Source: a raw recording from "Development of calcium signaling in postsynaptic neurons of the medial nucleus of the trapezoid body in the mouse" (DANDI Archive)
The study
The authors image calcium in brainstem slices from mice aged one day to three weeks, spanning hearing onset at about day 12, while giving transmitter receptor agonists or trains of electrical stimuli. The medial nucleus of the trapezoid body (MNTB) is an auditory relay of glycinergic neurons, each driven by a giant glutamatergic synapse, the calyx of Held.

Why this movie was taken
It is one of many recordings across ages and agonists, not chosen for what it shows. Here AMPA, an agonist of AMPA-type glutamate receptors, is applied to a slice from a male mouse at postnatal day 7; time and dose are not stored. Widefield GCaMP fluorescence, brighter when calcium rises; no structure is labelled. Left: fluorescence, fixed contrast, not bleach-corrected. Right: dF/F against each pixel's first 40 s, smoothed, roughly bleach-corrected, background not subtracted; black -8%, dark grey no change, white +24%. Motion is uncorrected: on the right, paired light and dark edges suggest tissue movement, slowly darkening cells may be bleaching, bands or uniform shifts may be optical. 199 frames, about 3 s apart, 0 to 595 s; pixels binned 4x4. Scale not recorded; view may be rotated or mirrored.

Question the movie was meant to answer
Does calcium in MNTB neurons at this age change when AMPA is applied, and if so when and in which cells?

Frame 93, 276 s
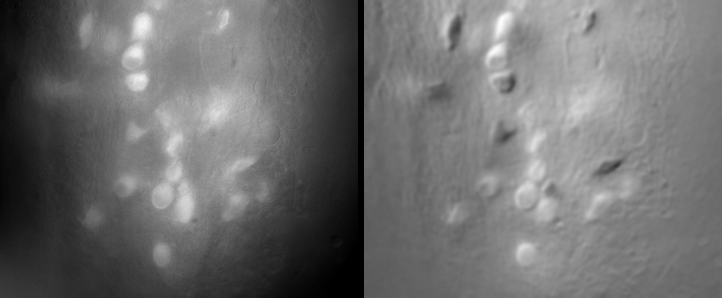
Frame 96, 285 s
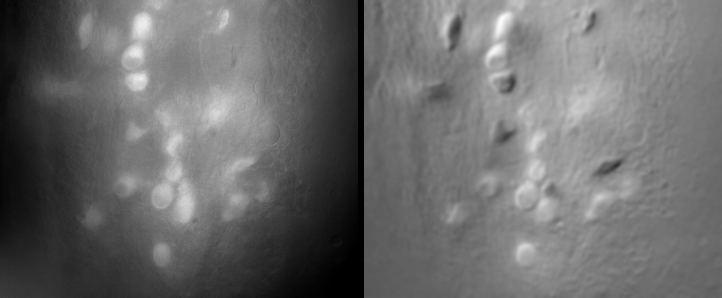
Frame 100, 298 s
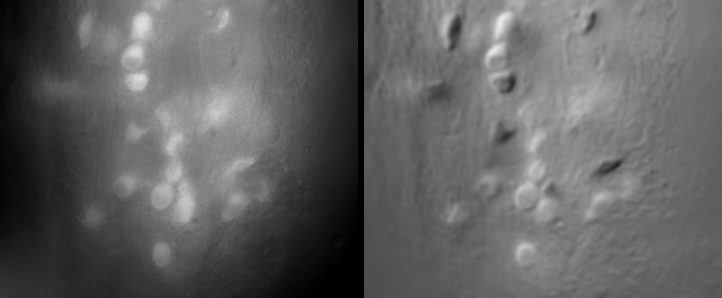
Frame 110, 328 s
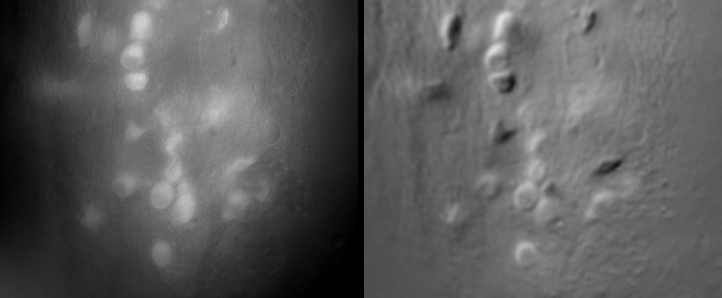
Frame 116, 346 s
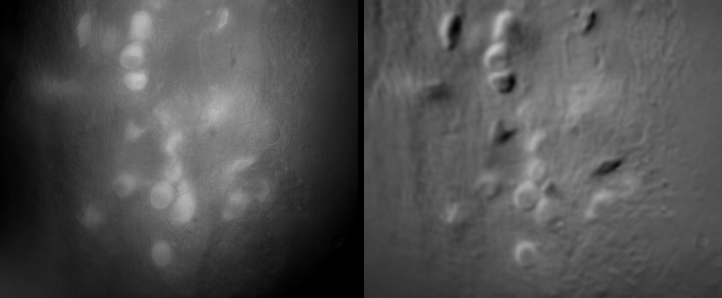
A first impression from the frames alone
Responding neurons swell progressively and do not recover, while most non-responders change little. Seen: after the calcium peak, the lowest soma grows to about twice its starting outline, and the round and dim-centred somata to about 1.6 times. The spindle-shaped cell does not grow, and other non-responders grow by a quarter or less. Outlines do not blur, and nothing shrinks back by 595 s. Known: sustained cation entry balanced by chloride can swell neurons. Inference: AMPA-driven salt loading, possibly early excitotoxic injury. At P7, high internal chloride or a weak sodium pump might also matter. The background does not mention swelling, and it undermines late dF/F as a measure of calcium clearance.

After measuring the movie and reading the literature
AMPA-exposed auditory neurons swell after their calcium peak
In one brain slice from a week-old mouse exposed to AMPA, six of the seven responding neurons that could be cleanly outlined grew to 1.4 to 1.9 times their starting area after their calcium rise and did not shrink back before the recording ended; the cause was not tested.

What is missing comes first: no drug-free movie, antagonist, volume dye or z-stack was available, so the cause of what follows is untested.

At postnatal day 7, the authors flood MNTB principal neurons with saturating agonist to measure calcium. In this slice, somata also grew. For about 160 s outlines hold steady. Calcium then rises, and close to the brightest frames outlines are still 0.97-1.07 of their start. Then they enlarge. Six of seven cleanly traced responders end at 1.43 to 1.90 (lowest 1.90, round 1.69); the seventh, the right blob, reaches only 1.22. Four of five bright non-responders stay at or below 1.25, and one small cell reaches 1.32. Growth correlates with the calcium rise across 14 cells of one slice. Two cells depend on the contour used: an earlier run put the top-left spindle at 1.43 and the right blob at 1.62. The link to responding is therefore less secure than the growth itself.

An optical cause is unlikely but not excluded. Changing gain leaves the area alone; artificial blur shrinks or only modestly enlarges outlines. Edges stay nearly as sharp in most cells, though the round cell's widen from 3.5 to 4.0 px, and tissue texture persists. The slice stretches by 3.8% along one axis, far too little. A change of section through each soma would need a z-stack to test.

Repetition is limited. In an NMDA movie from the same animal, five cells with a calcium rise end at 1.80, 1.53, 1.38, 1.05 and 0.70 (the last a tracking loss), while bright non-responders span 0.81-1.40. One cell is convincing; the split is not reproduced. In a second P7 AMPA movie three somata look larger, but its texture is largely lost. The third P7 movie and both P21 movies cannot be judged, so age dependence is open.

The best explanation is ordinary excitotoxic swelling: cations enter, chloride and water follow. That NMDA and domoic acid swell slice neurons is already reviewed (PMC8536653), and some NMDA-swollen cultured neurons never recover. 'No recovery' here means none by 595 s, with unknown washout.

The source paper does not mention swelling in the passages read or terms searched. What remains new is a case: AMPA, P7 MNTB, with size and calcium followed in the same cells. It warns that a region drawn around a soma at the start may no longer fit it late in a recording. Dilution of the indicator is not shown, and any effect on the published averages was not tested.

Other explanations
1. Focus or plane shift revealing wider sections (~8%). For: widefield, slice drift of 5-6 px, round's edge 3.5 to 4.0 px. Against: texture kept, other edges nearly unchanged, growth unequal between neighbours. Blur was tested; a different section through a soma was not and needs a z-stack.
2. Brightness or contrast artefact (<3%). Against: gain-independent in the lowest cell, and no growth near peak brightness. Clipping of the brightest cells at the display limit was not checked; it could distort bright non-responders but not readily the dim lowest cell (inference).
3. General tissue or perfusion change (~6%). For: 3.8% one-axis stretch, non-responders up to 1.32. Against: too small, and begins only after the response.
4. Phototoxicity or slice run-down (~5%). For: no drug-free movie. Against: areas flat for 160 s, then growth after the calcium rise.
5. Spreading depolarization rather than direct agonist action (~10%, overlapping the main explanation). No travelling wave was noticed in the supplied frames, but this was not measured.
6. Non-responders are dead or leaky cells (~50%, compatible with the main explanation); they would then be a poor negative control.

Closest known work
Nearest, PMC8536653 (opened): review stating that NMDA or domoic acid (an AMPA/kainate agonist, per the abstract of PMC3722092, a check, not opened) swells neurons in slices without spreading depolarization. Same kind of event. Left as new: AMPA itself, P7 MNTB, and size and calcium followed in the same cells.
PMC3758302 (opened): NMDA enlarges most cultured cortical somata within minutes; some recover after washout, others stay enlarged or rupture. Differs: NMDA, culture, cortex.
PMC10471688 (opened): chloride entry through SLC26A11 in hypoxic cultured neurons; cites Rungta 2015 (Cell; not opened) for excitotoxic swelling. Same proposed mechanism; different trigger.
PMC6673589 (Inoue and Okada 2007; not available): by its title, volume-sensitive chloride channels in excitotoxic injury.
PMC7377472 (opened): 100 uM AMPA for 16 h in midbrain cultures; fewer large neurons, no acute swelling.
PMC8416103 (opened): review of calcium-permeable AMPA receptor toxicity; no match for swell, edema or osmotic.
No hit concerned MNTB neurons swelling.

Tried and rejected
- First contour run: dim-centred 3.75x false (inner-to-outer edge jump); retraced with a larger minimum radius. That run also gave top-left spindle 1.43 (later 1.07), right blob 1.62 (later 1.22) and right hollow 1.20 (not retraced).
- topmid, tall and top-right not relied on singly; all are in the P value and correlation.
- Contours in rec_16244266 (0.65-3.75) rejected as edge jumps; focus not secure.
- P21 contours (1.12-1.84 in one; none in the other) rejected: texture matches fell from 299 to 12 and from 153 to 11 patches.
- rec_16244252: ~10 grey levels.
- Earlier draft overstated the NMDA repeat: it omitted the 0.70 cell and the pre-response growth of the 1.53 cell.
- Averaging: the main movie keeps every frame from raw 2 on; 4x4 binning, 8-bit display and my three-frame averaging cannot make outlines grow steadily over minutes (inference). Widefield projection can mix planes; see rival 1. Display clipping unchecked.

